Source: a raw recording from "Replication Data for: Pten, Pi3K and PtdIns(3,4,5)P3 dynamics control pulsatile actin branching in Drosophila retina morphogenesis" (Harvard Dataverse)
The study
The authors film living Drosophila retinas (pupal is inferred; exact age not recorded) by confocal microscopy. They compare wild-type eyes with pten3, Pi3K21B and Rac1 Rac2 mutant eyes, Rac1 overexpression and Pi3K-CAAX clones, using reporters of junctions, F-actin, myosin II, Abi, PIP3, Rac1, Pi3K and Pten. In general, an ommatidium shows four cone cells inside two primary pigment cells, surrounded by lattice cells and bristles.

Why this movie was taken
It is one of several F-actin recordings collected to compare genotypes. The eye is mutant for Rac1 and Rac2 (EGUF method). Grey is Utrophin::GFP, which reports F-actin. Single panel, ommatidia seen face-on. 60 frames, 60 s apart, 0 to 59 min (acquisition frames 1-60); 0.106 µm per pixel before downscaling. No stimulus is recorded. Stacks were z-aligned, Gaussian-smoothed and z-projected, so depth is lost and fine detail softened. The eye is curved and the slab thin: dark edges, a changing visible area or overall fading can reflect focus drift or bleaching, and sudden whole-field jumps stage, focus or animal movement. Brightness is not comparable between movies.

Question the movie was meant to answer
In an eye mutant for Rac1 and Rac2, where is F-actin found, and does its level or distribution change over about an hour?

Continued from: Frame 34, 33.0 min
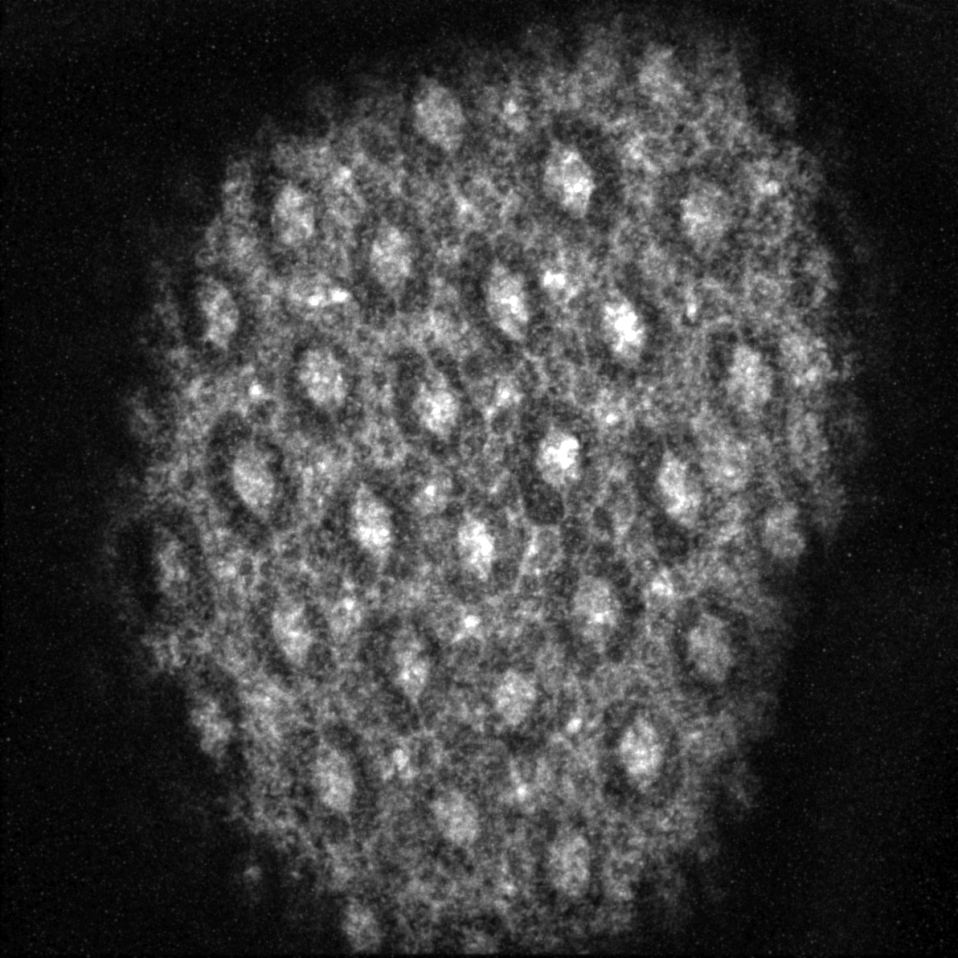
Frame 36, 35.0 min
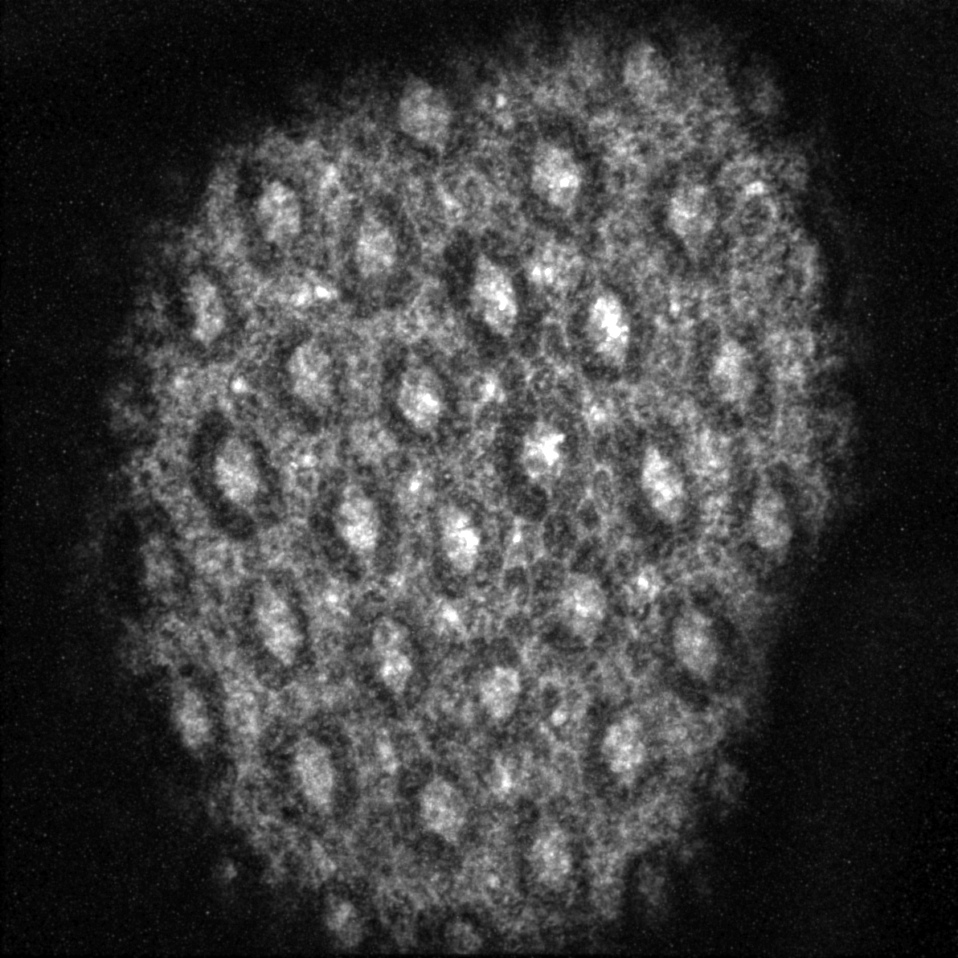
Lattice cells keep a cortical F-actin network without Rac1 and Rac2, and more of it is now in the slab. Between the core with the off-centre patch and the next ommatidium below, several small actin-poor cell interiors sit within thin outlines at 34 to 35 min. The streak below the rimmed lobe now resolves as a bright spot where thin lines converge, supporting an actin-rich lattice border or vertex.

A similar dark lobe appears at one pole of an upper-central core at 34 min and persists, and the surround of a right-edge unit becomes clearer. Such lobes in separate units fit primary pigment cells cut deeper. The first lobe looks smaller by 35 min, so its earlier enlargement was probably not steady growth.

The off-centre patch stays but becomes more angular. Beside the upper-central core, a compact interommatidial focus spreads into a diffuse cluster at 35 min, through local remodelling or a depth shift. Neighbours hold through the shared drift.

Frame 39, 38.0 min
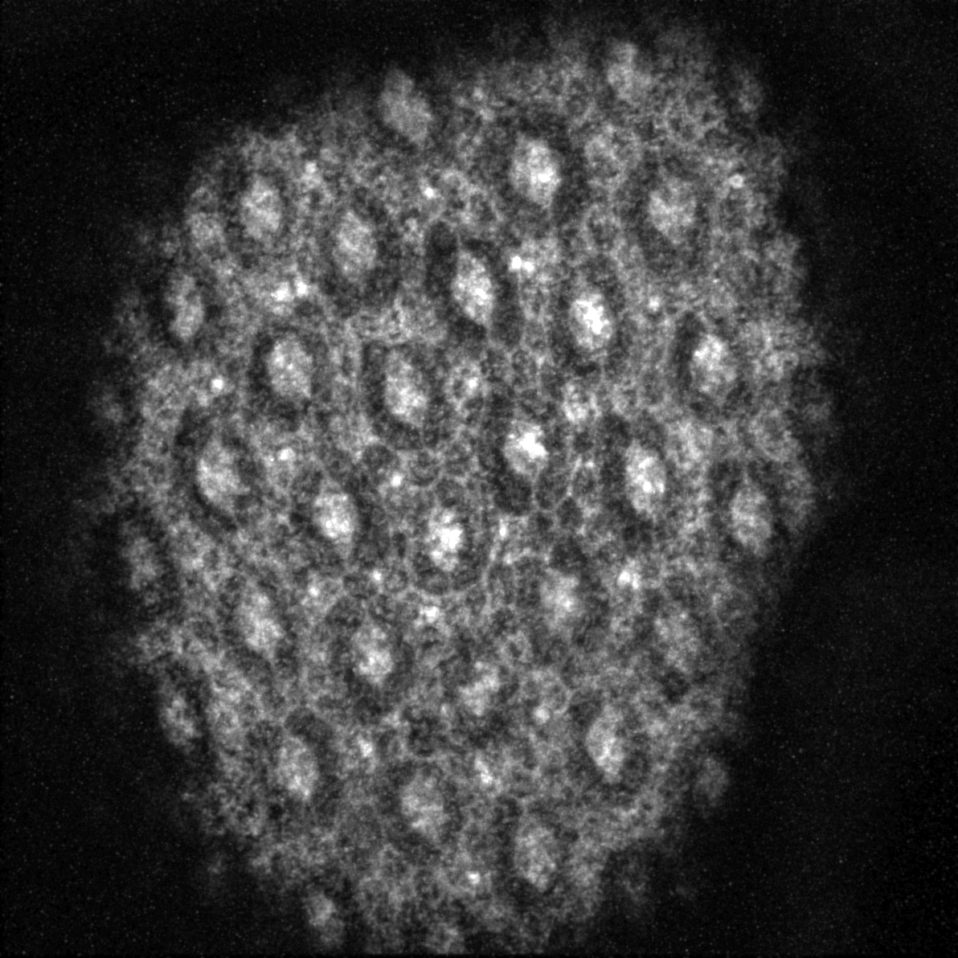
Lattice cells over a wider part of the central eye now show a continuous cortical F-actin network without Rac1 and Rac2. From 36 min, outlined polygons with dark interiors appear on the far side of the core with the off-centre patch, toward its neighbours, and most persist to 38 min. Around the core below and beside it, a thin F-actin rim also traces much of the outer edge of the pigment-cell zone by 38 min, probably the primary pigment-lattice boundary. A right-hand unit's dark surround sharpens while a lower-right core dims, so a tilt or depth change explains this better than new cortical assembly.

The diffuse cluster beside the upper-central core is a compact pair again from 36 min, so its spreading at 35 min was transient and weak evidence for remodelling. The dark lobe at that core's pole persists with a clearer rim, supporting a pigment-cell section. The off-centre patch remains, and neighbours hold through a shared drift.

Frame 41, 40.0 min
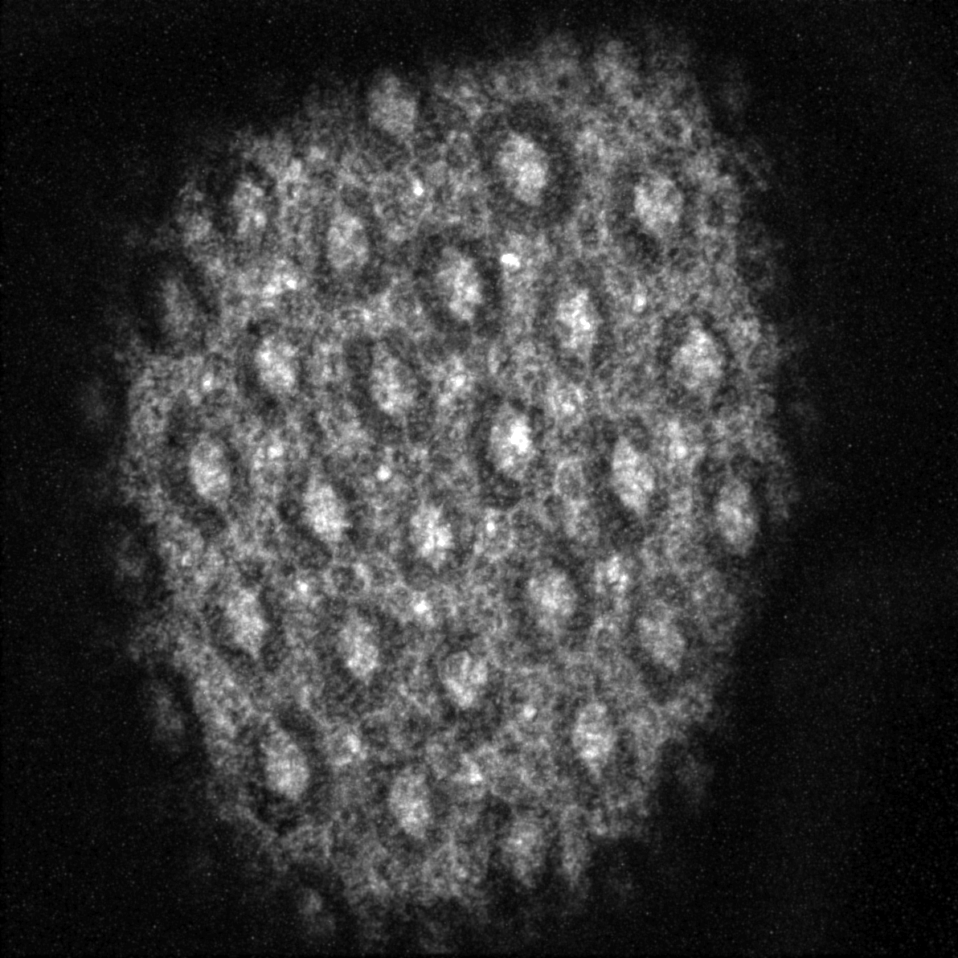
Lattice cells show their apical actin mesh again, probably because the slab jumped back toward the eye surface. At 39 min their cortical outlines around dark interiors are still clear in the central eye; by 40 min fine, diffuse F-actin replaces most of them, while several margin units fade and the visible dome shrinks. This repeats the 12 to 13 min switch and is too coordinated for tissue-wide actin assembly. One rounded outlined cell beside the core with the off-centre patch remains visible.

Primary pigment cells now form more even, F-actin-poor rings around that core and the upper-central one, whose polar lobes are no longer distinct. The lobes were therefore probably depth-specific profiles, and my earlier use of complete rings as a sign of a deeper slab was too simple. A lower-central core that looked irregular becomes rounder, again probably with depth.

The off-centre patch persists, whereas the compact pair beside the upper-central core reads as one elongated focus; fusion cannot be separated from the depth change. Neighbours hold.

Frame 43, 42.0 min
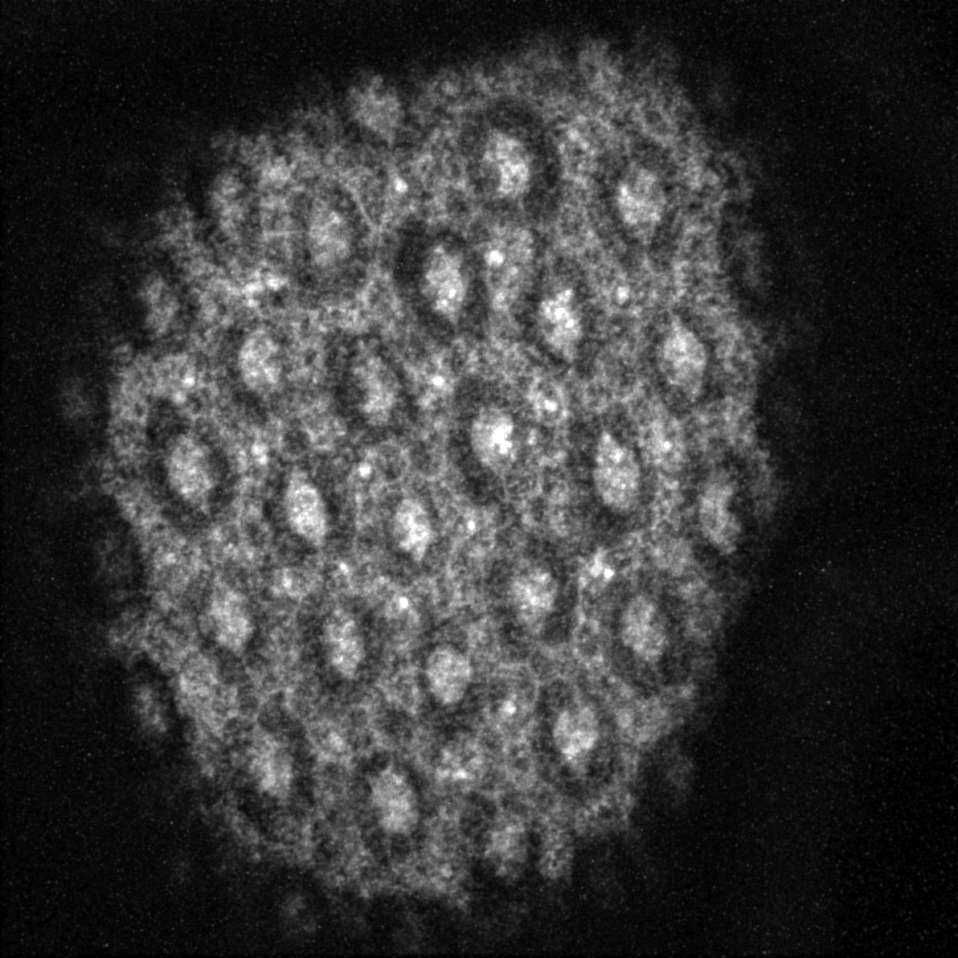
Lattice cells keep the apical F-actin mesh that returned at 40 min, with no renewed switch to sharp cortical outlines, so the slab probably stays near the eye surface. The rounded outlined cell beside the core with the off-centre patch is no longer distinct. The mesh texture differs from minute to minute, which could be apical actin turnover without Rac1 and Rac2, but noise and small depth shifts prevent a rate estimate.

In the upper-left eye, one ommatidium's core dims by 42 min while a thin F-actin line beside it, faint at 41 min, becomes clear. The line may be a pigment-lattice border or an actin bundle; a shallower local section could explain both changes. A lower-left unit also dims as part of an upper-right pigment ring appears, suggesting tilt.

The off-centre patch persists. Beside the upper-central core, the elongated focus becomes one rounded spot within a diffuse patch by 42 min, through local remodelling or depth. Neighbours hold through a shared drift.

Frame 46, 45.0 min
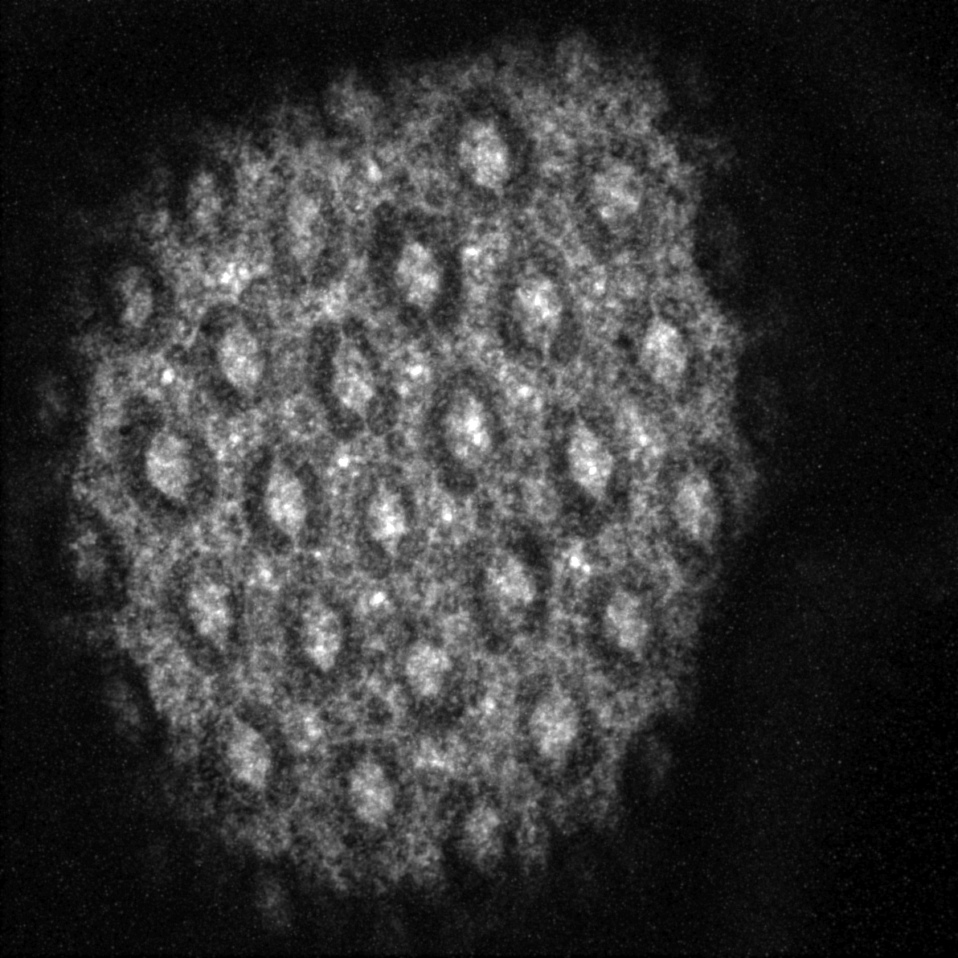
Primary pigment cells now form more continuous, F-actin-poor rings around many central cores, while lattice cells keep their diffuse apical mesh. The ring around the core with the off-centre patch is clear at 43 min, patchier at 44 and nearly complete at 45, so depth or tilt explains this better than steady cell expansion. Left-margin units also sharpen as the upper-right edge recedes, which suggests tilt. A thin F-actin line crosses the ring from the lower pole of an upper-right core at 44 to 45 min, probably a junction between its two primary pigment cells.

The off-centre patch weakens from 44 min and lies nearer the core's midline by 45. Actin could be redistributing there, but this now looks more depth-dependent than my earlier idea of a lasting difference among cone cells allowed. The thin line I noted in the upper-left eye is no longer distinct, so it was probably depth-specific too. Interommatidial foci largely keep their sites, and neighbours hold through a shared drift.

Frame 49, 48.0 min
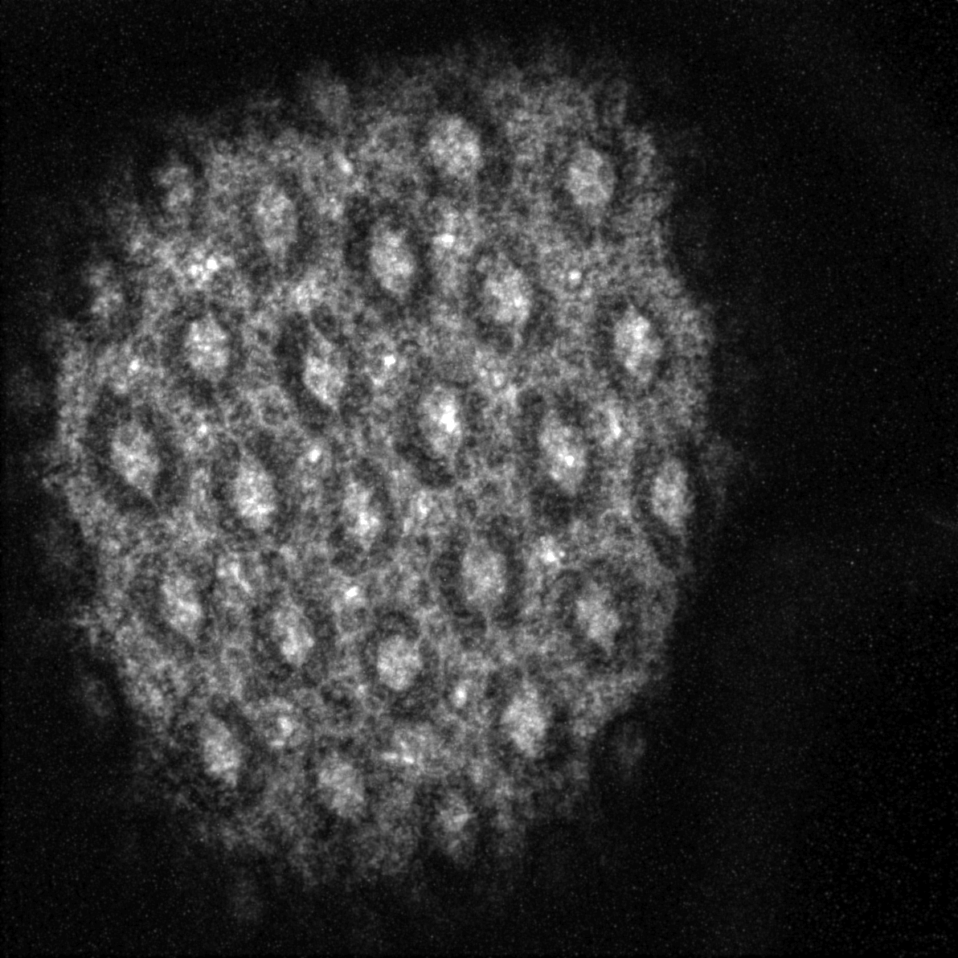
Lattice cells mostly keep their diffuse apical mesh; at 47 to 48 min only a few small, actin-poor interiors with thin outlines appear between left-central ommatidia, far fewer than in the clear cortical networks around 12 and 36 min. This is at most a slight change in which actin pool the slab samples. The pigment ring around a lower-central core becomes more complete, yet some left-margin units fade, so local tilt or depth explains these changes better than new assembly or a uniformly deeper slab.

The off-centre F-actin patch is strong again and lies to its original side by 47 to 48 min. Its weakening and shift at 44 to 45 min were therefore transient, which supports a lasting actin difference within that core, even if depth alters its appearance.

Most interommatidial foci keep their sites with small shape changes, and neighbours hold through a shared drift, with no tissue-wide F-actin rise or loss.

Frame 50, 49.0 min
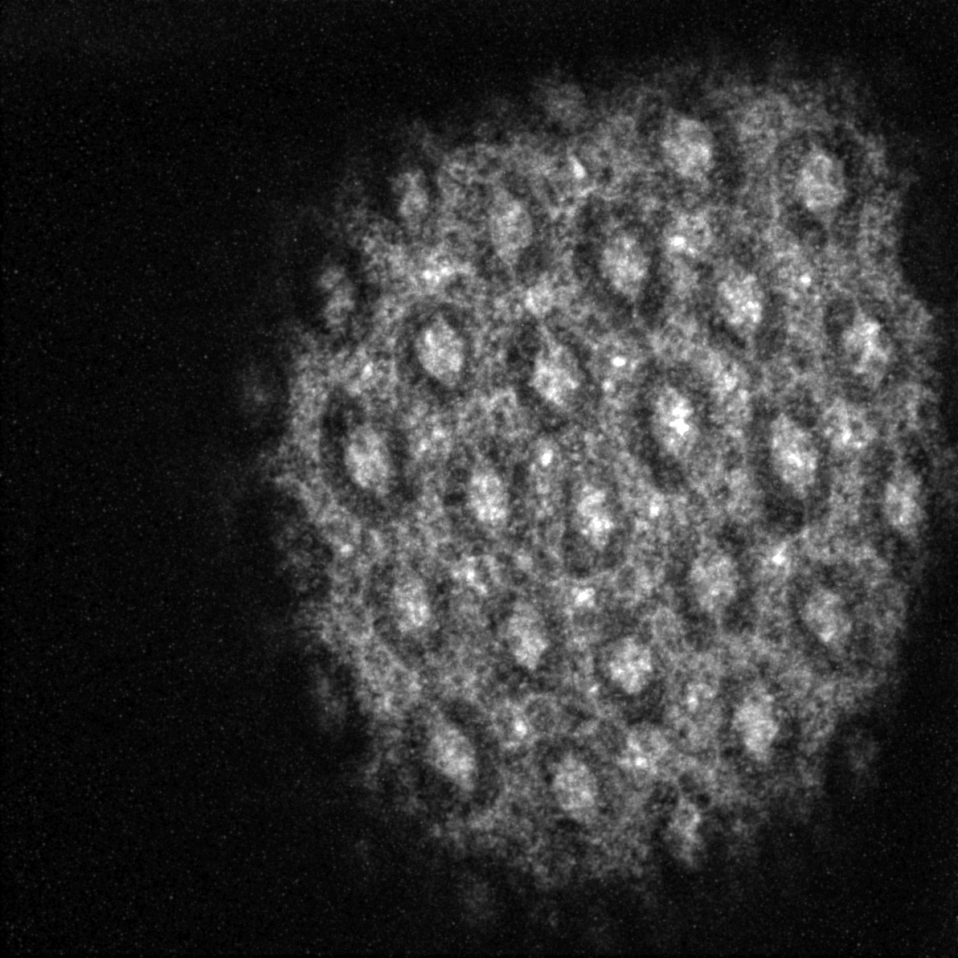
The whole retina shifts sideways by nearly two ommatidial spacings within this minute, while every unit keeps the same neighbours. The units move almost identically, so the displacement is near-rigid; cell migration or a contraction would have rearranged or deformed the array. It runs opposite to the slow drift of the earlier frames and nearly cancels the sideways part, returning the eye almost to its starting place. Recentring of the stage is therefore the likeliest cause, although movement of the animal is not excluded.

Matched unit by unit, F-actin keeps its layout. The off-centre patch is still in its core, now more branched, and several interommatidial foci hold their sites. Lattice cells still show mainly diffuse mesh with a few small dark interiors. Pigment rings become clearer around the off-centre-patch core and several left-side units, but patchier around the lower-central core whose ring had filled in by 48 min. These opposite changes suggest that the jump also slightly tilted the tissue or altered its depth, rather than that primary pigment cells changed shape. The short bar near the lower edge now reads as a compact spot, which could have the same cause. I see no tissue-wide F-actin rise or loss.

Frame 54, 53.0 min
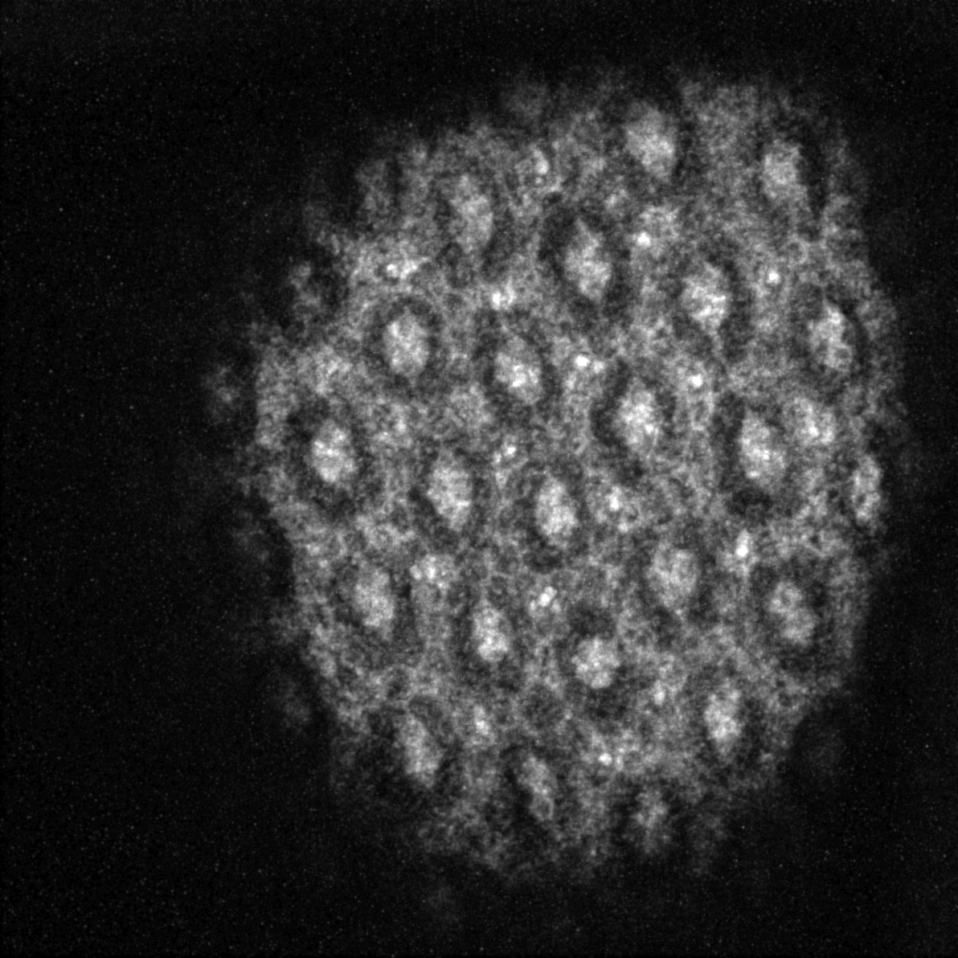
The retina keeps its F-actin layout after the jump, drifting slowly as a sheet with every unit beside the same neighbours, so the displacement did no visible lasting harm to the epithelium. In the core with the off-centre patch, the bright F-actin dims at 50 min, returns as a smaller spot at 51 to 52 and spreads more evenly by 53. Most neighbouring cores hardly change at 50 min, so the dip is local. Such minute-scale swings suit actin turnover or depth shifts. They also weaken the lasting difference among cone cells that I inferred again at 48 min.

Interommatidial cells gather actin at one place: in the diffuse band between an upper-left ommatidium and the next one below, a focus becomes bright by 52 min and compact by 53, while the upper-central focus hardly changes. Local assembly or gathering without Rac1 and Rac2 is plausible, though a structure entering the slab could look alike. Other foci keep their sites but change shape independently: a spot below the off-centre-patch core becomes several points, then mainly one. A thin line crosses the pigment ring from the lower pole of an upper-right core, clearest at 52 min, probably a junction between primary pigment cells. Lower-edge cores dim, suggesting some tilt.

